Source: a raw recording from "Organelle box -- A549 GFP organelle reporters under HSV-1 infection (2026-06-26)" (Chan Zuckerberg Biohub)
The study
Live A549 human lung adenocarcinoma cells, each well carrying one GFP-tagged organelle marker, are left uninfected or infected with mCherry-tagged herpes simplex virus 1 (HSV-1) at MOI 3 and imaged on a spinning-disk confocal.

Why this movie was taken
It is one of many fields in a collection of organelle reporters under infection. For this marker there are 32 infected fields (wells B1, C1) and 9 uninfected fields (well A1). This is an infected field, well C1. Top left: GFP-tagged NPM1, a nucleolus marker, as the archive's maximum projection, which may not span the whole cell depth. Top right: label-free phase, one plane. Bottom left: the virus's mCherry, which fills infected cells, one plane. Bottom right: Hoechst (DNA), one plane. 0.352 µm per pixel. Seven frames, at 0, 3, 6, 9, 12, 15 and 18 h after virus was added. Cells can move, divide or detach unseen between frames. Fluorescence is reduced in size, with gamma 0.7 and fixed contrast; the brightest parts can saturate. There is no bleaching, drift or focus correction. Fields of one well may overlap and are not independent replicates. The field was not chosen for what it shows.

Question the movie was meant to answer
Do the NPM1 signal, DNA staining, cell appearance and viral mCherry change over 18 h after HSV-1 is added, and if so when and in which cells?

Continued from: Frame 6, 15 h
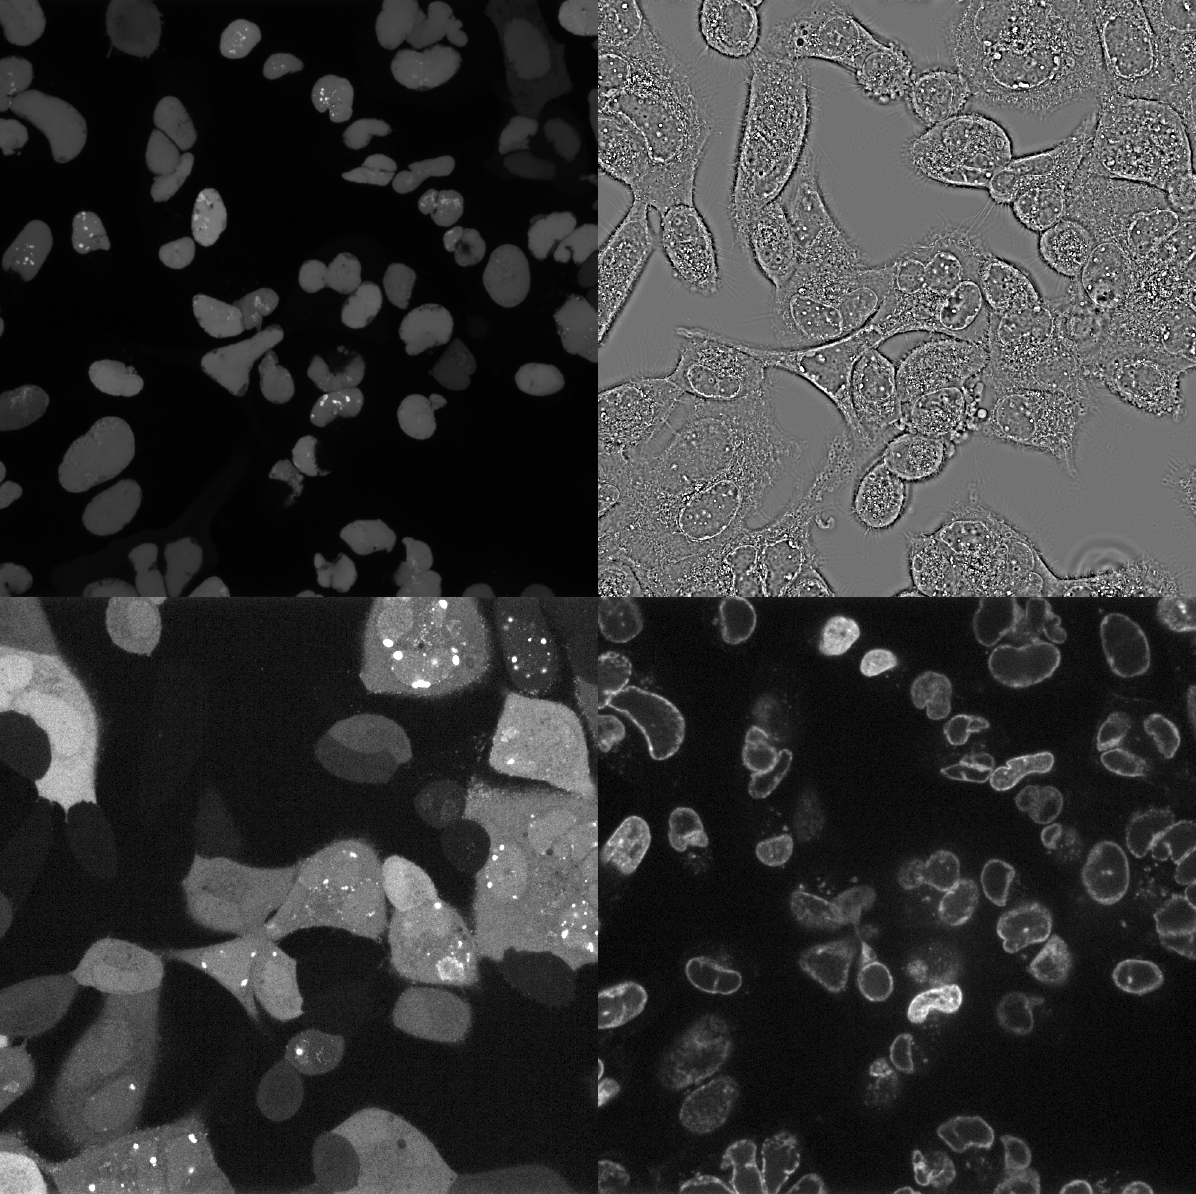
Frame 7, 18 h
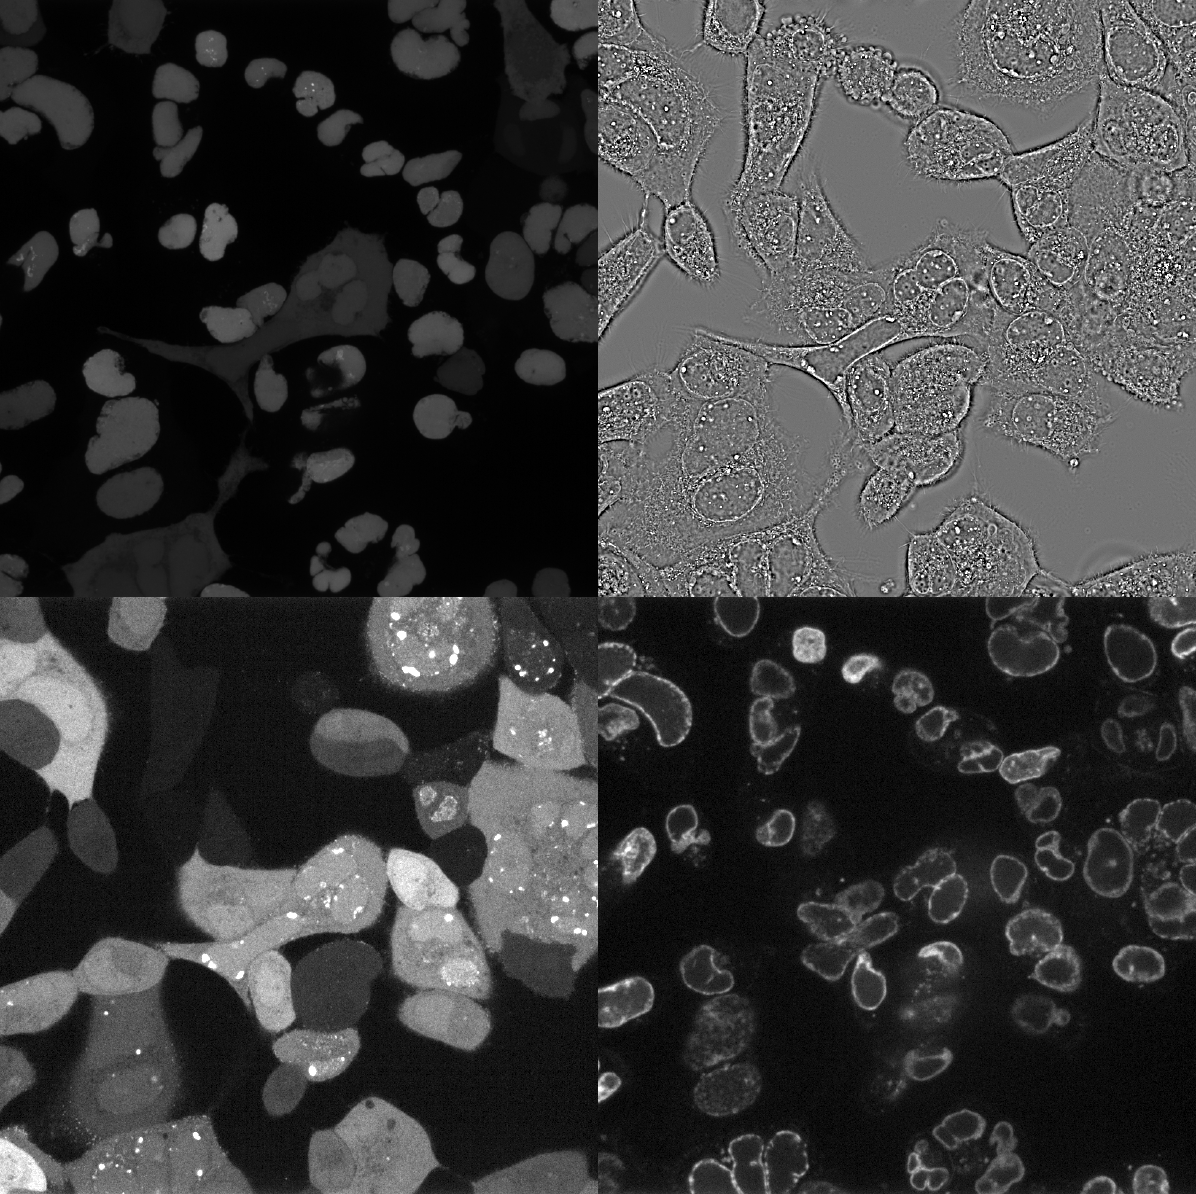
Late infection is breaking down nuclear retention of NPM1. In the centre, the mCherry-positive triangular cell and its foci-bearing neighbour still had bright nuclei at 15 h, with only faint haze outside; now dim NPM1 runs continuously through both, at similar levels. They may have fused, perhaps through viral glycoproteins. However, phase and mCherry still show a band where the triangular cell meets or crosses its neighbour, and the separate lower-left multinucleate cell has reached much the same NPM1 level. Simultaneous leakage in overlapping cells remains possible. The adjoining positive cell keeps bright nuclei, so it apparently stayed separate.

NPM1 escape has strengthened greatly in that lower-left cell and further in a positive cell at upper right. Chromatin rims persist in all these cells, so leakage or altered transport fits better than complete nuclear breakdown. Most other positive nuclei still retain NPM1, so escape probably follows nucleolar dispersal.

The large rounded central cell has gained clear mCherry. One of its overlying nuclei now shows a crescent of chromatin, while the other, brightly filled at 15 h, has blurred and its NPM1 has become streaky, perhaps by moving out of focus. A small cell right of centre has gained brighter granular mCherry over its nuclei while losing NPM1 specks. The remaining specks mostly mark weakly positive or mCherry-negative cells; uninfected fields keep bright nucleoli at 18 h, so stress from imaging alone is unlikely to explain their shrinkage.

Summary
A549 nucleoli hold NPM1 in a granular layer tied to ribosome assembly, while HSV-1 expresses and copies its genome in the same nuclei. At 0 h most cells had bright NPM1 condensates, though some were already weakly contrasted. By 3 h NPM1 was less condensed and dimmer across much of the field, before mCherry was detectable. At 6 h the first cells expressed mCherry, chromatin rims appeared in several nuclei, and the monolayer retracted, with gaps reaching about a fifth of the field by 12 h. Infection became visible cell by cell, covering nearly half of the nuclei by 9 h and most by 12–15 h. Rims became widespread, consistent with expanding replication compartments displacing host chromatin, and most remaining nucleoli shrank to specks. NPM1 lost its nucleolar concentration inside nuclei, probably as granular-layer binding weakened, while typical nuclear signal fell by more than half over 18 h. From 12 h it also entered a few cell bodies while chromatin rims persisted, suggesting impaired nuclear retention. By 18 h this was strong in several infected cells, two of which may have fused. Most other infected nuclei still retained dispersed NPM1.

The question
All four readouts change, and comparison with uninfected fields supports infection as the main cause. NPM1 declines from 3 h; mCherry appears at 6 h and rises through 18 h. Hoechst rims begin at 6 h, including in mCherry-negative cells, and are common by 12–15 h. Cells retract from 6 h, and some round up. At 9 and 12 h the nucleolar ratio is clearly lower in mCherry-positive nuclei than in negative ones. Two uninfected fields keep their nucleoli, close their gaps and show almost no rims or mCherry over 18 h, whereas two further infected fields repeat all these changes. Imaging or Hoechst stress alone therefore does not explain them. The comparison has limits: both uninfected fields come from one sparser well, so density and inoculum effects remain, and 3 h loss cannot be assigned to individual infected cells. Dispersal of B23 (NPM1) in HSV-1 infection is known, and viral UL24 contributes (PMC3019417); this movie does not identify the viral factor.

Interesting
1. NPM1 became dim and continuous through two neighbouring central cells between 15 and 18 h. They may have fused and shared it, or both may simply be at a late stage: a band still marks where they meet, and a separate cell reached a similar level. Escape is convincing and recurs in other infected fields, though a few uninfected cells also show cytoplasmic NPM1, some probably dividing. Fusion is uncertain. Frequent z-stacks with a cytosol-mixing assay, fusion-defective virus and an NLS reporter would test it.

2. The upper-right multinucleate cell had unequal nuclei at 6–9 h: two had nearly even NPM1, while a third kept remnants and granular mCherry. Its nuclei may have come from separate cells, because at 3 h the two dim ones appeared inside a rounded cell and the third outside. The difference may thus be inherited rather than show nucleus-autonomous progression. Granular mCherry also matched several other nuclear outlines at 9 h, so nuclear accumulation looks general. Three-dimensional, frequent imaging with labelled viral genomes and ICP4 or ICP8 would help.

3. NPM1 dispersed and dimmed at 3 h without visible mCherry, in all three infected fields examined but hardly in the uninfected ones, and one 15 h nucleus lost its clear nucleoli while Hoechst stayed filled. Nucleolar loss may precede bulk chromatin displacement, and because the nucleoplasm did not brighten, signal loss may accompany redistribution. I am moderately sure of the order, less so of the mechanism. UV-inactivated virus, immediate-early protein staining, total NPM1 measurement and nascent-rRNA labelling could separate gene expression from virus entry or inoculum effects.

